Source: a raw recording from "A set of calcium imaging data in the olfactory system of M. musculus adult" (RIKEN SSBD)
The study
Two-photon GCaMP imaging in living adult mice of olfactory sensory neurons and of mitral/tufted cell dendrites in olfactory bulb glomeruli, under controlled nasal airflow. Series vary airflow rate, odor, dilution, and periodic versus continuous airflow.

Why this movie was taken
It is one trial of many, here benzaldehyde 1:100 (inferred from the label 'Bz100') with continuous airflow instead of sniff pulses (label 'Con'); the odor itself may be pulsed. The file name also carries 'Val' (valeraldehyde, used in sister trials). The signal is taken to be mitral/tufted dendrites in glomeruli; the GCaMP variant is not recorded. Both panels show the same 509 x 24 µm strip, 0.66 µm per pixel. Top: fluorescence in gray. Bottom: dF/F against the mean of 47-52 s: black no change, red +30%, yellow +80%, white +150% or more (clipped), blue -25%, cyan -50%. 207 frames, 0.106 s apart, each the mean of 3 scans, cover 47.0-68.8 s of a 76 s recording. Stimulus times are not recorded; odor onset at about 54 s is inferred from sampled trials of the series. No motion or bleaching correction, so movement or focus drift can also change dF/F.

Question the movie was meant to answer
Does fluorescence along the strip change around odor presentation under continuous airflow, and if so where, when and in which direction?

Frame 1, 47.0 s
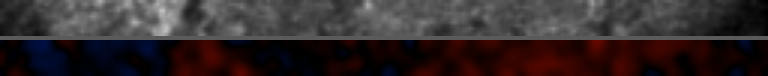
The strip crosses the glomerular layer of the olfactory bulb, where mitral and tufted cells spread their apical dendritic tufts to receive input from olfactory sensory neurons. Each glomerulus collects axons from sensory neurons expressing one odorant receptor, and in mice is usually some 50-100 µm wide, so this 509 µm strip probably samples several. Sensory axons release glutamate, the tufts depolarise and calcium enters, brightening GCaMP; periglomerular and short-axon cells can hold the tufts back, so an odor may excite some glomeruli and suppress others. Inhalation normally delivers odor in pulses and paces this input, and airflow itself can drive sensory neurons mechanically. Continuous flow removes the imposed pulses, testing what benzaldehyde does to the tufts without them.

The tufts are now at rest, well before the inferred odor onset. Fine-grained, uneven resting fluorescence fits packed dendritic neuropil, and the dark gap beside its brightest part may be a vessel or a border between glomeruli. Calcium signal sits slightly above the baseline mean along much of the strip and slightly below it near the bright neuropil. Because this frame belongs to the baseline, these small offsets probably reflect spontaneous activity, noise or slight movement, rather than an odor response.

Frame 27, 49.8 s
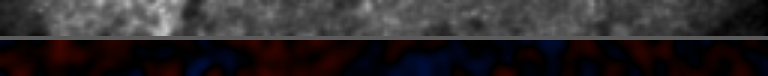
The tufts are still at rest, and their calcium wavers around baseline without any sustained rise or fall. The strongest swing is a brief rise to about +9% just past the dark gap at 47.5 s. The bright neuropil starts about 2% below its mean and is about 4% above it by 49.3 s, while the tissue beyond the dark gap dips to about -4% and has recovered by 49.7 s. These swings reverse within about a second, which supports the earlier reading that the first offsets were not a response.

The flicker has glomerular structure. Two ends of the same stretch of neuropil, some 40-100 µm apart, waver together, whereas neuropil on opposite sides of the dark gap does not, and at 49.3 s the two sides have opposite signs. Independent noise would not stop at such borders. Tufts of one glomerulus share sensory input and are electrically coupled, and in other work external tufted cells burst spontaneously, so each glomerulus probably has its own shared resting activity. The resting structure holds its place, arguing against drift. Any odor response must outlast and exceed this flicker.

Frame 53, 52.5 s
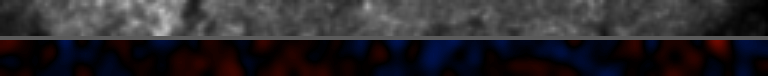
The tufts remain at rest, and no odor response has begun. Neuropil just beyond the dark gap rises twice, to about +6% at 50.3 s and about +4% at 51.5-51.7 s, while the bright neuropil on the other side stays near or below baseline. Each rise is gone within a few tenths of a second. Their confinement to one side of the gap, with both ends of the stretch moving together as before, suits brief spontaneous activity shared by coupled tufts better than noise.

At 52.0-52.1 s the whole strip dips by about 3-5%, then returns to a mixture of small rises and falls by 52.5 s. A simultaneous dip across several probable glomeruli is more likely a small focus or brightness change than local inhibition, although shared modulation remains possible. The baseline window has now closed without a lasting departure, so steady airflow alone is not visibly driving calcium up or down here.

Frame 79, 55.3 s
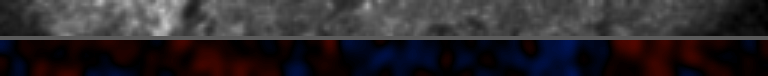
A stretch of neuropil in the middle of the strip brightens briefly around the inferred odor onset, but no sustained response follows. Calcium signal there is about 4% below baseline at 52.9 s, crosses it repeatedly, and peaks at about +8% at 54.3 s, the strongest rise of this stretch so far. It is down to about +2% by 54.8 s and slightly below baseline by 55.3 s.

The rise spans about 160 µm, twice the median diameter of a mouse glomerulus, about 78 µm [PMC12686850], so it may involve two neighbours, although the whole stretch wavers as one unit at rest. It stops sharply where the resting neuropil dims, and the tissue beyond dips by about 5%, while the bright neuropil near the dark gap barely changes. Such an edge fits a border between glomeruli with separate input. A spontaneous burst, a weak first reaction to benzaldehyde or a brief focus shift could each explain the rise. It only matches the largest earlier flicker past the gap and does not outlast it, so an odor response remains unproven.

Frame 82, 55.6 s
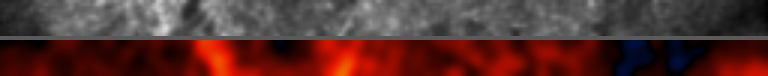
Tuft calcium rises abruptly along most of the strip, the strongest departure from baseline so far and about 1.5 s after the inferred odor onset. Neuropil just beyond the dark gap was already slightly raised at 55.4 s; then, within one 0.1 s step, it reaches roughly +50%, as does a second slanted band about 80 µm away. Mid-strip tissue that was below baseline moves above it, while the bright neuropil rises only weakly. A stretch some 65 µm wide near the far end stays partly below baseline, behind the same border that limited the rise at 54.3 s.

Benzaldehyde-driven glutamate release onto several glomeruli could depolarise their tufts together, with weak input or local inhibition sparing that stretch. However, both bands are narrower than a glomerulus and follow dark structures, and a thin process becomes visible at the second. A small tissue or focus shift could therefore contribute. Persistence will help decide.

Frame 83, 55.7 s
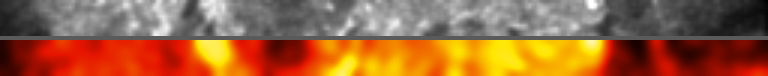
The tufts now show a strong, broad calcium rise, the best candidate so far for a benzaldehyde response. Within 0.1 s, about 190 µm of mid-strip neuropil climbs from a weak rise to roughly +60-90%, and the bright neuropil before the dark gap, barely raised a moment ago, reaches about +30-40%. Sensory axons are probably releasing glutamate onto several glomeruli almost together, with coupling between tufts helping each glomerulus rise as a unit.

The strongest region stops at the same border as the 54.3 s rise, and a patch just past the dark gap also lags, so neighbouring glomeruli probably receive different drive. Tissue beyond the border is now slightly above baseline, which weakens the earlier suggestion of inhibition there. Sideways movement should pair rises with falls, and none are evident; a focus shift could still add to the rise, especially in the narrow band beside the gap, which reaches about +90%. Persistence is still untested.

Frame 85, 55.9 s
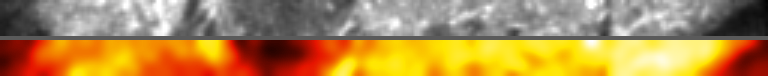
The glomerulus beyond the border has now joined the response and overtaken its neighbours. Its tufts climb from about +15% to about +60% in one 0.1 s step, then to about +120% in the next, and fine processes stand out from tissue that was dim at rest. The rise fills about 70 µm, roughly one glomerulus, and stops sharply at the border, as expected if tufts share one receptor's input. This corrects the idea that this stretch was spared: it was delayed by 0.1-0.2 s. Its sensory neurons may have reached threshold later, or early inhibition may have briefly held its tufts back.

Mid-strip tufts have just passed a peak near +90% and begin to fall, while the bright neuropil keeps climbing to about +60%. The patch past the dark gap rose only to about +20% and is already fading, so its tufts probably receive little drive or are soon inhibited. These separate time courses make a focus shift an unlikely main cause, although the narrow band beside the gap, falling from about +85% to +65%, remains ambiguous.

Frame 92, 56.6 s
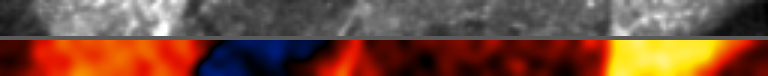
The response now splits into distinct glomerular time courses and starts to cycle. Mid-strip tufts fall from about +80% to +15-20% within 0.3 s, rise again to about +40% at 56.4 s, then fade to about +10%. The glomerulus beyond the border peaks at about +130% at 56.0 s, sinks over four steps to about +40% by 56.4 s and rebounds to about +95%, so its second beat, like its first, comes about 0.2 s after its neighbour's. Bright neuropil holds near +60-70%, then drops to about +45% by 56.6 s.

Repeated rises without imposed sniff pulses need a pacemaker: pulsed odor, residual nasal airflow with breathing, or feedback between tufts and interneurons. The far glomerulus halves in about 0.2 s, which a fast indicator can follow; one GCaMP6f mouse line has a half-decay of about 140 ms [PMC4177405].

The patch past the gap sinks to about -5% over some 50 µm. Lateral inhibition by periglomerular or short-axon cells, or less sensory drive, could lower it, and small movement could mimic so shallow a dip.

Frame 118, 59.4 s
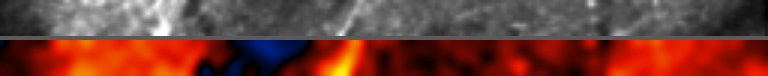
The tufts now respond as a steady train of beats, one every 0.6 s, about 4 s after the rise began. The far glomerulus peaks near +80-95% at about 56.7, 57.3, 57.9, 58.5 and 59.1 s and sinks to about +30-40% between beats. Mid-strip tufts beat at the same rate but nearly in antiphase, peaking at about +10-17% at 57.0, 57.6, 58.2, 58.8 and 59.4 s and dipping to about -8 to -12% in between. Bright neuropil cycles with mid-strip, between about +50% and +25%.

The curved processes of the far glomerulus and the slanted process beside mid-strip brighten in alternation, as each set of dendrites would when filling with calcium at its own phase. Tissue shifting in depth could also do this, but the rhythm was absent at rest, when breathing would have moved the tissue too, and sideways displacement at this rhythm is below 0.1 µm. In sister trials of a closely similar strip, valeraldehyde gives the same 0.6 s beat with both regions peaking together, so neither movement nor fixed reciprocal inhibition readily explains the alternation. The phase probably depends on the odor. The patch past the gap cycles weakly, mostly just below baseline.

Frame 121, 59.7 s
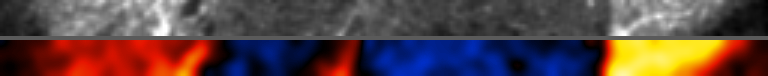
The far glomerulus fires its seventh beat of the train while mid-strip tufts sink into their trough. After barely changing until 59.5 s, the far glomerulus jumps from about +36% to +76% in one 0.1 s step and reaches about +90% at 59.7 s. Over the same two steps, mid-strip tufts go from about +14% to -11% across about 150 µm, and the bright neuropil, which cycles with mid-strip, eases from about +43% to +26%.

A volley of sensory input, with coupled tufts firing together, could produce the far rise. Mid-strip tufts, which peaked about 0.25 s earlier, are then between volleys, so their fall need not mean that the far glomerulus inhibits them. The curved processes brighten and the slanted process fades with the same timing, as dendrites of two differently timed glomeruli would. The drop below baseline shows that mid-strip calcium falls under its resting level between beats, whether through inhibition or a pause in tonic sensory drive. The far glomerulus and bright neuropil stay above baseline throughout the cycle, so their sustained excitation is the firmer result.

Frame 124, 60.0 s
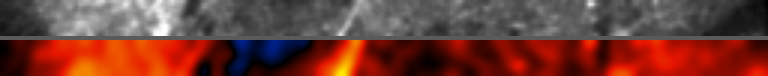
The far glomerulus finishes its beat within about 0.3 s as mid-strip tufts begin theirs. Calcium signal beyond the border falls stepwise from about +90% to +70%, +47% and +27%, while mid-strip tufts climb from about -11% through baseline to roughly +13%. The bright neuropil passes its own trough near +21% and strengthens to about +42%, in step with mid-strip.

The far fall is about as quick as a fast GCaMP variant can follow once calcium entry stops. Its curved process dims and the slanted process brightens to about +80% at its peak, now for the seventh time, as expected from two sets of dendrites filling at different phases. Neighbours released from short-axon-cell inhibition could give the same order, but so could separately timed sensory volleys, and the movie does not report inhibition.

The far glomerulus and bright neuropil stay excited about 4.5 s after onset. Past the gap, the shallow dip eases from about -9% to -3%, so that patch follows the mid-strip rhythm rather than showing steady local inhibition.

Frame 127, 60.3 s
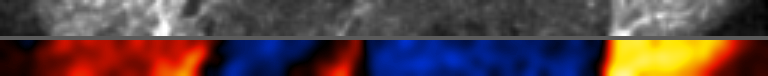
The far glomerulus beats again, 0.6 s after its last peak, and mid-strip tufts fall into their trough with it. Its calcium signal climbs from about +27% to +44%, then to +81% by 60.2 s and +87% by 60.3 s. Mid-strip tufts fall over the same steps from about +13% through baseline to roughly -12%, and the bright neuropil eases from about +42% to +22%.

The beat recurs at about 1.65 Hz with almost no jitter. That regularity fits pulsed odor or airflow, or very even breathing drawing odor past the sensory neurons; sniff-linked activity of tufts is well known in mice [PMC6597857]. A rhythm generated only by tuft-interneuron feedback would be expected to wander more, though this cannot be excluded. The curved process brightens as the slanted one fades to about +20%, following the calcium of the two regions.

The patch past the gap deepens to about -9% along with mid-strip, which weakens the case for separate local inhibition there. Excitation in the far glomerulus and bright neuropil still persists.

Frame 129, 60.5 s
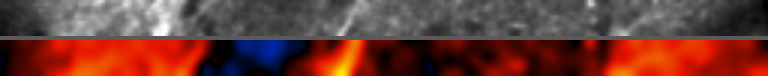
The far glomerulus ends its eighth beat and mid-strip tufts start their next one, completing another cycle. Its calcium signal drops from about +87% to +60% and then +38% in 0.2 s, while mid-strip tufts rise from about -12% to roughly +8%, together along the whole stretch. Bright neuropil strengthens to about +35%. This fall follows the last by 0.6 s, so the rhythm holds.

Sensory axons serving mid-strip probably release glutamate as the far glomerulus is clearing its calcium. Short-axon cells releasing mid-strip tufts could produce the same order, but nothing here separates that from differently timed input. The curved process dims, the slanted process brightens to about +85% at its peak, and small bright spots stand out beside the border with the mid-strip beat, as they did at its first peak, so they probably belong to mid-strip dendrites.

The patch past the gap eases from about -9% to -5% and its dip narrows to about 40 µm, following mid-strip weakly. Less tonic sensory drive or weak inhibition could keep it low.

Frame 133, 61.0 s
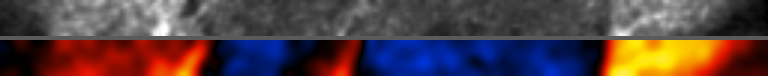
The far glomerulus beats for the ninth time, 0.6 s after the eighth, with mid-strip tufts again falling as it rises. Its calcium signal first sinks to about +25% at 60.6 s while mid-strip tufts reach about +18%. It then climbs to about +58% and +85% by 60.8 s and is already easing, to about +74%, as mid-strip tufts reach roughly -12%.

The far glomerulus follows mid-strip by about 0.27 s, a little under half the cycle, and this lag has changed little since the response began. Two glomeruli whose sensory neurons or local circuits answer each odor pulse with different delays would keep such a lag, whereas mutual inhibition remains possible but is not required. The curved process brightens while the slanted one fades to about +20% and the bright spots beside the border dim.

The bright neuropil is slowly waning: its beat peaks have slipped from about +54% near 57 s to about +42%, while the far glomerulus nearly keeps its peak. Adaptation of the sensory neurons or of their terminals could do this. The patch past the gap again deepens to about -9%.

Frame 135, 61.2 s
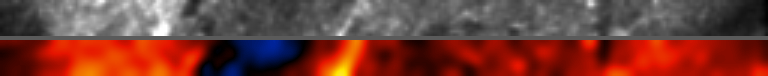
The far glomerulus ends its ninth beat within about 0.2 s as mid-strip tufts start their next, 0.6 s after the previous switch. Its calcium signal drops from about +74% to +48% and then +29%. Mid-strip tufts rise from about -12% to +15%. The end beside the border sits about 5% higher than the end beside the slanted process throughout, but both ends rise together, so no wave of inhibition or release passes along the stretch and its tufts behave as one functional unit.

The slanted process brightens to about +90% at its peak and a bright spot returns at the border, in step with mid-strip, while the curved process dims. Differently timed calcium in the two glomeruli accounts for this.

Bright neuropil recovers to about +39%, a little below its beats near 60 s and well below its early ones, in keeping with slow adaptation or falling input. The patch past the gap eases to about -5%, with a core some 40 µm wide, still compatible with weak inhibition or reduced drive.

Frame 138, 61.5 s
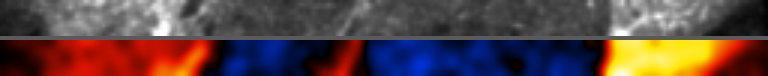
The far glomerulus starts its tenth beat about 0.6 s after the ninth, with mid-strip tufts falling again, so the rhythm holds. Its calcium signal stays near +30% until 61.3 s, then jumps to about +72% and +94% in two 0.1 s steps, as mid-strip tufts fall from about +17% to -9%.

Mid-strip tufts beside the slanted process dip slightly below zero one step before those nearest the border, but only because they start about 6% lower; both ends fall at the same time. Inhibition spreading from the far glomerulus, or tilted tissue sliding through focus, should instead produce a travelling order. A shared drop in input to one functional unit fits better. The curved process brightens as the slanted one fades to about +18%, following the two regions' calcium.

Bright neuropil eases from about +40% to +25%, close to its last few troughs, so its excitation persists. The patch past the gap deepens again to about -9%, along with mid-strip.

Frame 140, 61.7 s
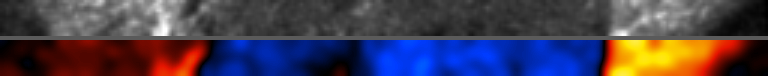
The odor response now loses its beat: the mid-strip rise that should follow does not begin. The far glomerulus holds near +90% at 61.6 s, then slips to about +70%, while mid-strip tufts keep falling, from about -9% to -17% and -20%, although one cycle earlier they were already back near -2% at this point. Bright neuropil halves from about +25% to +12%, its lowest since onset and below its earlier troughs.

A shared fall suggests that sensory axons are releasing less glutamate, through the end of the odor pulses or adaptation. Mid-strip, which leads the cycle, would show a missing pulse first, while the far glomerulus is only finishing its last delayed beat. Lateral inhibition alone would not readily explain all three declining. The slanted process, which beats with mid-strip, falls to baseline, and the curved process stays visible because the far glomerulus is still active. The deeper mid-strip dip shows what lies beneath the beats: tufts with less calcium than at rest, through inhibition or lost tonic drive.

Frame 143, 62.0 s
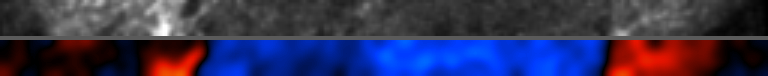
The odor response is now collapsing in a real fall of tuft calcium. The far glomerulus drops smoothly from about +70% through +49% and +33% to +23%, and mid-strip tufts make no further beat. A loss of roughly a third per 0.1 s, a half-time near 0.2 s, suits calcium clearance seen through a fast GCaMP. Bright neuropil also sinks, to about +4%. Since all regions stop together after ten regular beats, sensory input has probably ended, rather than each glomerulus adapting on its own.

Mid-strip tufts stay near -21 to -24% and the patch past the gap near -15%, now one dip about 265 µm wide that includes the slanted process at about -11%. Because the dip does not lift as the far glomerulus fades, inhibition from that glomerulus is not obviously sustaining it; lingering post-odor inhibition, reduced resting sensory drive or slightly displaced tissue could. The narrow edge of bright neuropil beside the gap keeps some signal, up to about +45% at one spot, so a few processes there may clear calcium more slowly.

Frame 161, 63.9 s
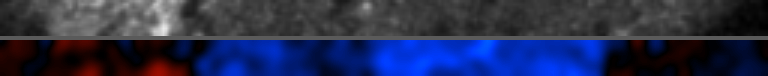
The tufts' excitation now ends while the mid-strip dip stays, so the two have come apart. The far glomerulus pauses near +20-28% until 63.0 s, drops to about +6% by 63.3 s and is almost at baseline by 63.9 s, its fine processes fading with it. Bright neuropil stays near +3%. The beats stopped at about 61.7 s, so this plateau is a residue of excitation, perhaps lingering odor on that receptor or persistent tuft firing, ending about 8 s after onset.

Mid-strip tufts hold near -20 to -24% and the patch past the gap near -14 to -17%, together about 275 µm wide and deepest in the 155 µm beside the border, with no rhythm left. The residual spot beside the gap falls to about +20%. The dip's sharp edge at the border and its steadiness fit suppressed tonic tuft activity. Periglomerular or short-axon-cell inhibition could cause it, but in other mice suppressed tuft calcium nearly always came with suppressed glutamate input [PMC8059884], so lost background sensory drive is at least as likely. A sustained depth shift remains possible; recovery toward baseline would help tell them apart.

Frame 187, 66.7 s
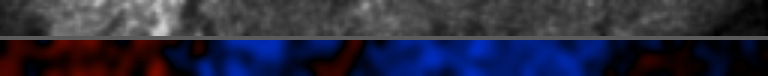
The mid-strip tufts are slowly regaining calcium after the odor response, and their dip shallows from about -20% to roughly -12% over nearly 3 s. This gradual climb is unlike the earlier 0.6 s beats. Fading periglomerular or short-axon-cell inhibition, or sensory drive returning to its resting level, could let tonic tuft activity recover.

The recovery is uneven: the slanted process returns to baseline first, at about 66 s, splitting the dip into about 75 µm past the gap and about 160 µm beside the border. Bright neuropil edges up, to about +6-8%. The fine pattern of mid-strip neuropil also grows more like its resting pattern as the dip shallows, although a sideways offset of about 0.7 µm that built up since onset remains. Recovering dendrites would restore that pattern, but so would a slow return in depth, so focus remains an alternative.

The far glomerulus rises weakly, to about +8% at 64.3 s, then flickers around baseline. Its excitation has ended, and the neighbours' dip outlasts it by about 3 s, so its own activity is not needed to sustain the dip.

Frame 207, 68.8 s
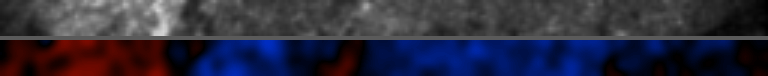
The tufts settle into a new steady state instead of returning fully to rest. The mid-strip dip's recovery stalls: it wavers around -10% on both sides of the slanted process, so I would no longer describe that recovery as continuing. The far glomerulus only flickers around baseline, and its neighbours' dip has now outlasted its excitation by about 5 s. Lingering inhibition or reduced resting sensory drive could keep tonic tuft activity low.

Bright neuropil stays raised, reaching about +12% at 67.4 s and ending near +9%, while mid-strip tufts show no matching rise, and uniform bleaching cannot explain the opposite signs. In sister valeraldehyde trials the after-dip also includes the bright neuropil but spares the patch past the gap, so its pattern changes with the odor. That favours altered activity over a fixed artefact, though a small depth offset could still add to it.

Overall, benzaldehyde probably excited several glomeruli from 55.6 s, in ten beats 0.6 s apart until about 61.7 s, with the far glomerulus lagging mid-strip by a little under half a cycle and keeping a weak residue to 63 s. Tissue movement is an unlikely main cause of the beats; lateral inhibition remains unproven.

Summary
Each olfactory bulb glomerulus pools sensory axons expressing one odorant receptor. Their glutamate depolarises mitral and tufted cell tufts, calcium enters and GCaMP brightens, while local interneurons can inhibit the tufts. Until 55.4 s, the tufts showed only weak, short-lived fluctuations, shared within glomerulus-like stretches. From 55.6 s calcium rose across most of the strip: mid-strip tufts reached about +90%, and the glomerulus beyond the border followed up to 0.2 s later, peaking near +130% at 56.0 s. The response then ran as ten beats 0.6 s apart (about 1.65 Hz) until about 61.7 s. The far glomerulus lagged mid-strip by about 0.27 s, so the two nearly alternated: about +80-95% falling to +30% in the far glomerulus, about +10-18% falling to -12% in mid-strip tufts. Bright neuropil beat with mid-strip but stayed excited, waning slowly. The beats stopped in all regions together, the far glomerulus kept about +25% until 63.0 s, and mid-strip tufts sank to about -24% before ending near -10%, with bright neuropil slightly raised.

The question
Yes. Fluorescence clearly changes after the inferred odor onset: weak, mixed resting signal at 47.0 s becomes a broad rise at 55.7 s. Excitation lasts longest in the far glomerulus and bright neuropil, both above baseline at opposite phases of the beat (60.0 and 61.5 s), until about 62-63 s. Mid-strip tufts rise first, then dip below baseline between beats and continuously from 61.5 s to the end. The patch past the dark gap rises briefly, then dips. Two sister valeraldehyde trials show the same ten-beat timing with a different phase and after-dip pattern, so the response is locked to stimulation and shaped by the odor. Without a recorded stimulus time or blank trial, benzaldehyde remains the probable cause rather than a proven one. The decreases may be inhibition, reduced sensory drive or partly a small drift.

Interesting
First, the rhythm is almost clock-like, although the airflow is labelled continuous. It is absent before and after the response and has the same period and number of beats in all three trials. Pulsed odor or airflow is likely, or very even breathing, and the reading of 'Con' as continuous airflow may be wrong. I am fairly confident that it is calcium activity and not mainly movement. Recorded valve, airflow and respiration signals would settle the pacemaker.

Second, the far glomerulus lags mid-strip by a little under half a cycle here, but the two peak together for valeraldehyde. Phase therefore probably depends on the odor and glomerulus, and fixed reciprocal inhibition is an unlikely explanation. With one benzaldehyde trial, confidence is moderate. Repeats, with imaging of sensory axons, would show whether the delay arises in the nose or the bulb.

Third, the mid-strip dip outlasts the far glomerulus's excitation by about 5 s. In other work suppressed tuft calcium usually came with suppressed glutamate input [PMC8059884], so reduced tonic drive may matter as much as lateral inhibition. Confidence is low, because a drift of about 0.7 µm built up since onset. Glutamate imaging, motion correction and local GABA-receptor block would test it.

